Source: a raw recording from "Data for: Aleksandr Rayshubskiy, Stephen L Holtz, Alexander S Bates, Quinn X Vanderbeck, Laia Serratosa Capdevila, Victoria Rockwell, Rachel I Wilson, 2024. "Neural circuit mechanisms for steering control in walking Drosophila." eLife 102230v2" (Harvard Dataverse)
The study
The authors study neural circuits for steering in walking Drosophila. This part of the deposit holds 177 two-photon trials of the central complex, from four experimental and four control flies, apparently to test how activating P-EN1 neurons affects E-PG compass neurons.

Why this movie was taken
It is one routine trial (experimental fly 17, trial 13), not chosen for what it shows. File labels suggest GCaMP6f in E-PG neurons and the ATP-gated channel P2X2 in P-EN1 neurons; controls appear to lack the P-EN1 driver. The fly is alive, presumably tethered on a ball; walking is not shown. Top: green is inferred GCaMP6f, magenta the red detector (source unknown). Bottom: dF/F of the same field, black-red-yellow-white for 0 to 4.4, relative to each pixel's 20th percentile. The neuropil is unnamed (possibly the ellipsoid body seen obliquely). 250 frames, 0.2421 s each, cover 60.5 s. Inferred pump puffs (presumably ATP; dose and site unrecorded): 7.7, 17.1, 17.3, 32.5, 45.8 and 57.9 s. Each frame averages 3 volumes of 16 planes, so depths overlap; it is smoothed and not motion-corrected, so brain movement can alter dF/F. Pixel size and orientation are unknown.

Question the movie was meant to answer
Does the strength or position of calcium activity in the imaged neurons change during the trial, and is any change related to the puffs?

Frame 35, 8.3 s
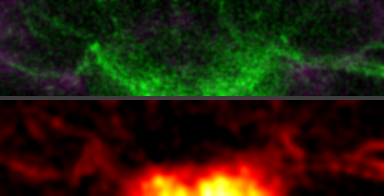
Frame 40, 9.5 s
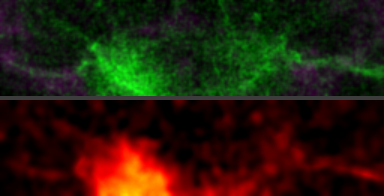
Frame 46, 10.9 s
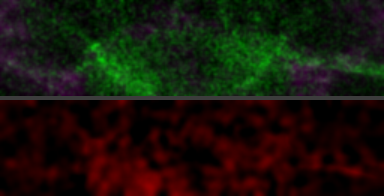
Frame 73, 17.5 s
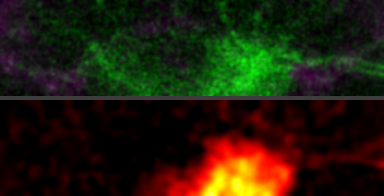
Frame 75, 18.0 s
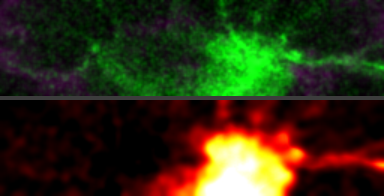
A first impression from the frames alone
After each puff the E-PG patch re-forms higher in the same flank, always displaced the same way from the driven border zone. Seen: the notes record a border-weighted surge after each puff or pair, then a fall, then a smaller patch in or spreading up the far flank (about 9.2, 20.2, 34.7 to 35.0, 49.1 and 60.3 to 60.5 s). The shift from border to upper flank goes the same way every time. It even follows a brief drift the opposite way at 47.9 s. Established: local P-EN drive can relocate the E-PG bump, and flies can turn to correct an imposed heading error. Inference: the fixed direction could be relaxation of the ring network away from the driven sector, rebound or adaptation in P-EN1 cells, or a stereotyped corrective turn. The later course, over the arch at 20.7 to 22.4 s and 51.0 to 52.7 s or by a switch to the spot's flank at 9.5 and 35.2 s, often leads back toward the sectors used spontaneously. That hints at a return to a preferred heading.

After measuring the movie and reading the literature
Compass activity slides back after forced shift
After brief puffs pushed a fly's internal compass signal to one side of its ring, the signal usually left that zone within seconds, but not always in the same direction, and similar drifting occurred without a logged puff; the source paper already describes such returns as the fly turning to correct its heading.

E-PG neurons carry a bump of activity round the ellipsoid body that stands for heading. P-EN1 neurons push it when the fly turns, so puffing ATP on P2X2-expressing P-EN1 cells imposes a false turn. The first reader saw the bump fade from the lower border after each puff and re-form higher in the same flank, always the same way.

The tests that would settle the cause cannot be run here: there is no walking, no second puff site and no puff-timed driverless control. The test that can be run, direction over more puffs, went against the claim. Upward motion occurs in 7 of 15, 7 of 15, 8 of 14 and 8 of 14 puffs in successive windows.

I unwrapped the ring and followed the bump around each puff. The driven position is constant: lower right, 111-165 degrees in 15 of 15 complete puffs from three flies. In this trial some ascent follows four of five puffs, largest after 17.2 and 57.9 s, and only after an overshoot the other way at 32.5 and 45.8 s. The first puff fails: the bump is on the opposite flank by about 2 s and the claimed patch lasts one frame, at the border. Brain movement is under one pixel in this movie and the red rise looks like bleed-through. The cropped lower ring, indicator decay and depth averaging could produce part of the 're-forms higher' look, though not the travel over the arch at 20-22 s.

A second trial of the same fly goes up in 3 of 3; fly 19 in 2 of 4, leaving the same sector both ways; fly 22 in 0 of 3. Without a logged puff, fly 19's bump slides up the same flank in 12 of 21 visits and down in none.

Earlier bump position predicts the exit in 7/9, 6/9, 6/8 and 7/8 usable puffs by window, versus 4/9 to 5/8 for 'always up'. This favours corrective return but is not reliably above chance. Only 7 of 13 displaced bumps returned, 4 within 6 s, and fly 17's second trial took 8-9 s. Spontaneous wandering therefore remains a serious rival.

The source paper, with ball data, reports that the bump jumps to the same place each time, and that a compensatory turn, usually 1.0-1.5 s later, returns it in 40% of trials, on average by the shortest path. Overshoot and reversal is not in the text read, but rests here on two clear events.

Conclusion: a partly correct description of a jump and return the paper already reports, probably mixed with spontaneous heading change. The corrective turn is inferred here, not shown.

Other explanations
1. Spontaneous heading changes or preferred sectors, unrelated to correction (about 0.22). For: 12 up versus 0 down without a logged puff in fly 19 trial 32; slow or absent returns in 9 of 13. Against: departure from the driven sector mostly follows the puff within 2-3 s; fly 17 itself supplied almost no unstimulated visits to test (main 0, trial 26 2).
2. Ring relaxation, adaptation or rebound with a fixed sign (about 0.1). For: overshoot then reversal in main 32.5 and 45.8; brief back-flicks in main 7.7 and fly 19 8.5. Against: direction at chance over 15 puffs; opposite exits in fly 19; 0 of 3 up in fly 22 at 2.4-2.9 s. A decisive test (other puff sites, ball data) cannot be run.
3. Imaging and display (about 0.08): the cropped lower ring makes a bump leaving the bottom seem to re-form higher; slow GCaMP decay of the surge can unmask a weaker bump; averaging 3 volumes of 16 planes mixes depths. This could produce part of the 'border then flank' look and the single-frame flicks, but not the travel over the arch at 20-22 s. Brain motion is too small in the main movie (<=0.8 px).

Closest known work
PMC12279373 (opened, nearest): same preparation and very probably the same data; stereotyped jump, then return by a compensatory turn. Left as new: only the untested intermediate overshoot-and-reverse course. Green et al. 2019 (not found open; known only as cited in PMC12279373): same stimulation and compensatory turn. PMC10881393 (opened for passages): flies regain heading after a visual bar jump; perturbation is visual. PMC10881397 (opened for passages): compensatory turn to goal after a cue jump, and P2X2/ATP in the bridge but for PFL2 cells. PMC5440168 (opened for passages): P-EN/E-PG coupling and bump offset in turns, ex vivo P-EN activation; no bump-return course found in the passages. PMC5529380 and PMC5306390 (not opened; abstracts): ring-attractor models.

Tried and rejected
Brain motion as cause in the main movie (<=0.8 px). Registration first failed on a library argument and was rerun. Display clipping (same signs with linearised green in nearly all main bins). Red dye or movement as cause (red rises only where green does). Fixed direction (7/15 to 8/14 up). Puff-specificity of upward motion (present without logged puff). Short-path return as a proven rule: 6/9 to 7/8 by window, not reliably above chance. Not testable: driverless puff-aligned control, walking, other puff sites.

